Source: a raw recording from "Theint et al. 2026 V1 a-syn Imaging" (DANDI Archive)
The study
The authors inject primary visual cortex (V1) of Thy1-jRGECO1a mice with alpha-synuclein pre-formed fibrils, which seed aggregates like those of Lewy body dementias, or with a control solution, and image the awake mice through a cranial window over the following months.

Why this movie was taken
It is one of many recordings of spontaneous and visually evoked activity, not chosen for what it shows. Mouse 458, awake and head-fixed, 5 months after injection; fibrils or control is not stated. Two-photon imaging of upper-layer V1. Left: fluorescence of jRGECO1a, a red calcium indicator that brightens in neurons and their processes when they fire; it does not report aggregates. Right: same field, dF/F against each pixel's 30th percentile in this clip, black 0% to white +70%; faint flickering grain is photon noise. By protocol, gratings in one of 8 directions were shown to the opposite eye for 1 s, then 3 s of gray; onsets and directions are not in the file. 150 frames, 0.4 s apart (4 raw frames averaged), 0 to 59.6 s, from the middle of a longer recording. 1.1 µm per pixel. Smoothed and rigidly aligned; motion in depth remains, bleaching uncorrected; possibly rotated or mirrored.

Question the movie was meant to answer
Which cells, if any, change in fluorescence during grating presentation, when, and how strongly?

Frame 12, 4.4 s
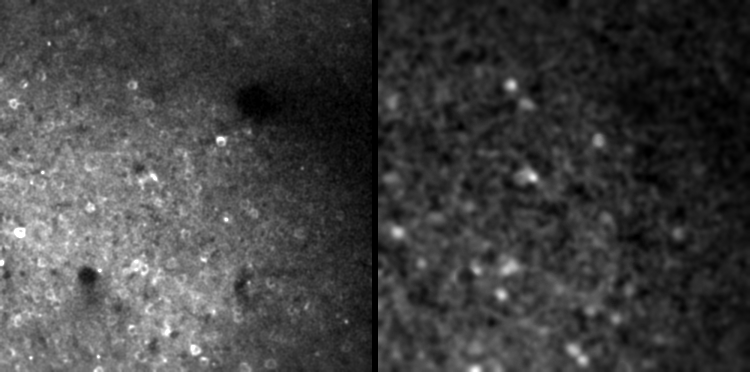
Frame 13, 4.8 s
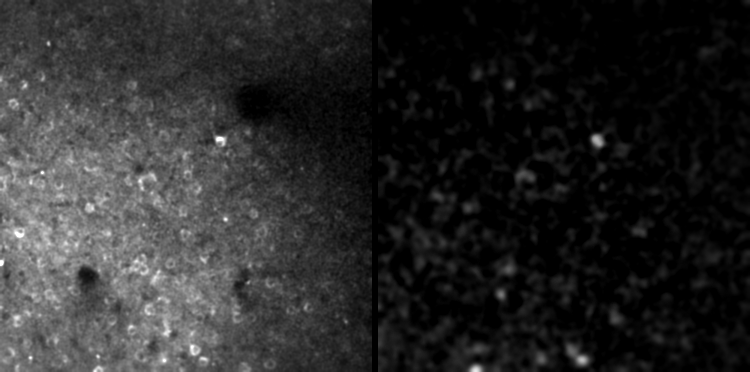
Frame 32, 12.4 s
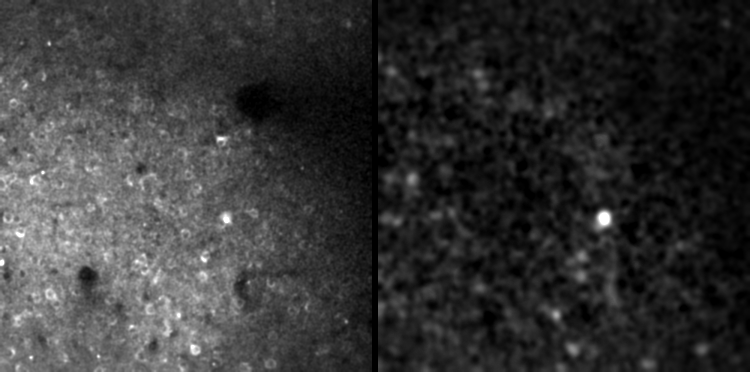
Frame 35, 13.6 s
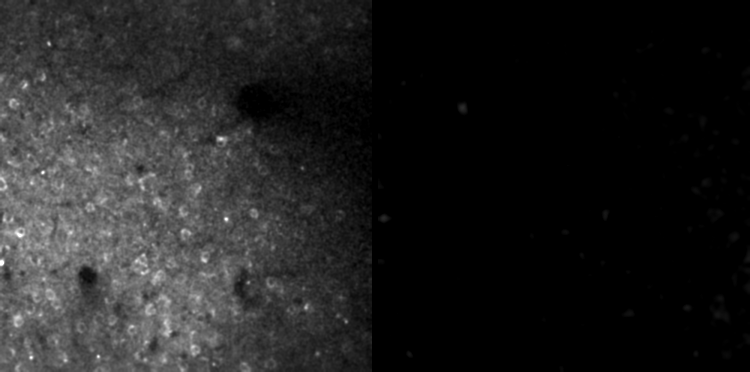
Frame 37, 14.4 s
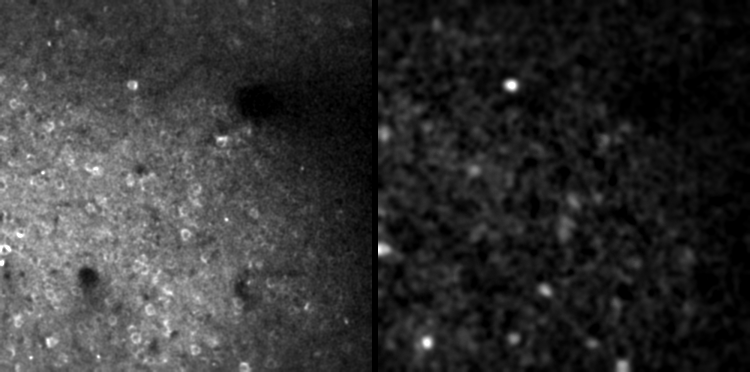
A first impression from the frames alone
The tuned responses look like a sequence stepping 135 degrees, so cells firing 12 and 20 s apart would prefer neighbouring directions rather than opposite ones. Seen, with the earlier notes: number the eight 4 s slots 0 to 7 from the start. The neuron above the elongated vessel answers in slots 0, 3 and 6 (0.4/32.4, 12.4/44.4 and 56.4 s). The bottom corner cell answers in 4, 7 and 2 (16.4/48.4, 28.4, 40.4 s). A bottom-edge cell answers in 3, 6 and 1 (12, 24, 4 s and again at 44, 56, 36 s). A second, late bottom-edge cell answers in 1, 4 and 7 (4.8, 16.8, 28.8 s). Reordered as 0-3-6-1-4-7-2-5, each set is one contiguous block. Inference: a fixed 135-degree (or 225-degree) step would put directions 45 degrees apart at 12 and 20 s spacing, so each block would be an ordinary smooth tuning curve. The weak slots 2 and 5 (8.4/40.4 and 20.4/52.4 s) would also be neighbours, a poorly represented part of direction space here. This competes with the summary's opposite-direction reading. In this scheme opposite directions fall 16 s apart, where similarity is low, which would imply strong direction selectivity in these cells. The order was found after looking, and few cells were used.

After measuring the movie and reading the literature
Repeating grating order hides ordinary smooth tuning
In this recording eight visual stimuli seem to repeat every 32 seconds, and those 12 or 20 seconds apart activate overlapping neurons, as if they were neighbouring directions in a sequence stepping 135 degrees, although the true order is not in the file.

What could not be tested comes first: no stimulus log or held-out part of this recording was available, and the paper could not be opened. The angles are therefore inferred.

The reader proposed that gratings step through direction space by 135 degrees, so neurons firing 12 and 20 s apart prefer neighbouring directions.

The timing is real. The population pattern recurs most strongly at 32, 44, 12 and 20 s, within two frames of each 4 s slot. Individually, 17 of 68 separated somata repeat over 32 s, about 3 being expected. The named neurons answer in the listed slots, with some extra responses; the one above the vessel reaches about 70% in both repeats of slot 3.

Against all 2520 circular orders of eight slots, the proposed one ranks first or second, also without the reader's cells. In 13 of the 17 repeating cells the second-best slot is a neighbour in this order; in none is it the putative opposite. Held-out responses fall to 54% one step away and about 13% two steps away, as a smooth tuning curve would give. Three slots forward cannot be 'opposite' throughout a cycle of eight, so the earlier opposite-direction reading fails as a general rule.

My first pass found no 32 s repeat in two other mice. That was wrong: slow drift hid it. After filtering, both other grating movies show the same lag rule (p at most 0.001, allowing for choice of phase), and three spontaneous movies do not (p 0.19-0.92). The order ranks 2 to 4 in each, and first when the two are pooled. The effect there is small, its single-cell support weak (26 of 48 and 19 of 28 curves), and the best phase in mouse 967 is earlier than a clock from raw frame 0 predicts.

Other evidence goes against a firm claim. Two of eight links (6-1 and 5-0) are unsupported, so the main clip gives two chains, 0-3-6 and 1-4-7-2-5. Cycle 2 alone ranks the order 5th to 14th. A fixed arbitrary order with orientation-tuned cells wins 19-29% of bootstraps. The proposed order also implies almost no response to opposite motion, unlike published superficial V1 (PMC7092962).

Averaging, alignment and excerpting cannot create a cell-specific 32 s pattern, and residual motion has no such period; the 60 s excerpt does limit the test to 15 trials.

The responses thus look ordinary. The nearest work (PMC10959658) already shows that V1 similarity recovers a circle of angles; only the inferred order of this dataset's stimuli is new. It says little about alpha-synuclein, and the Methods may simply state the order.

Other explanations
(1) Arbitrary fixed order with orientation-tuned cells (opposites 3-6, 4-7, 2-5, 0-1): R2 0.42 against 0.48 in the main clip, winning 19-29% of cell bootstraps; on the two other mice pooled, 0.16-0.19 against 0.52-0.65 (order of this type fixed from the main clip, slot alignment partly assumed). For: typical V1 has weaker direction selectivity. About 10%.
(2) The two chains joined differently (0-3-6-5-2-7-4-1), or a near order such as 0-1-4-7-2-5-6-3, which slightly beats the proposed in some windows and is the best order on the 68 separated ROIs. About 10%.
(3) Natural 45 deg step: neighbour similarity -0.25, rank 2431 of 2520. Excluded only under smooth tuning: with a free angle profile it is a relabelling of the proposed order.
(4) Eight orientations 22.5 deg apart with the same three-slot rule: would explain the missing opposite lobe, but contradicts the stated eight directions. About 6%.
(5) Artefact. Averaging 4 raw frames, the 60 s excerpt, rigid alignment, fixed contrast and 8-bit display have no 32 s structure; I measured the left panel, not the baseline-corrected one; 0.05% of left pixels saturate; residual shifts are at most 0.3 px with no 12/20/32/44 s period. Full-field brightness does correlate at those lags (0.20-0.42), so frame means were subtracted in most tests. The same pipeline gives nothing in spontaneous movies. Below 2%. The excerpt does limit the test to 15 trials, under two cycles.

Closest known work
Nearest: PMC10959658 (passages opened). Mouse V1 population similarity recovers a circle of grating angles; same principle, but with known, densely sampled angles and far more cells. What is left as new is only the inferred order of this dataset's stimuli.
PMC7092962 (passages opened): direction selectivity by depth in mouse V1; gives the expected opposite-direction response, larger than here.
PMC6181368 (passages opened): Thy1-jRGECO1a mice with eight-direction gratings and tuned responses; order not inferred.
PMC9981605 (passages opened): predictable against random grating sequences in V1; relevant because a fixed order is predictable; different design.
PMC8643497 (abstract only): alpha-synuclein cortex imaging; no order question.

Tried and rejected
My own earlier conclusion that the other grating movies lack the 32 s repeat: rejected after high-pass filtering. Wide response window: diluted the effect. First match for the vessel cell (265,256) was the wrong soma; corrected to (219,224) in a check. Main-clip control phases: proposed order ranks 130-291, and small lag-3 excesses remain there after filtering. Spontaneous movies: no lag-3/5/8 excess. R2 with a free angle profile cannot separate 45 from 135 deg steps. Single-cell 32 s repeats (r>0.7) in mouse 693 at the chosen phase are 9 of 103, against 3-8 at other phases, and in 967 7 of 44 against 0-3: weak. In 693 same-slot curves exceed far ones in 31 of 47, in 967 in 17 of 26, against 35 of 36 in the main clip.

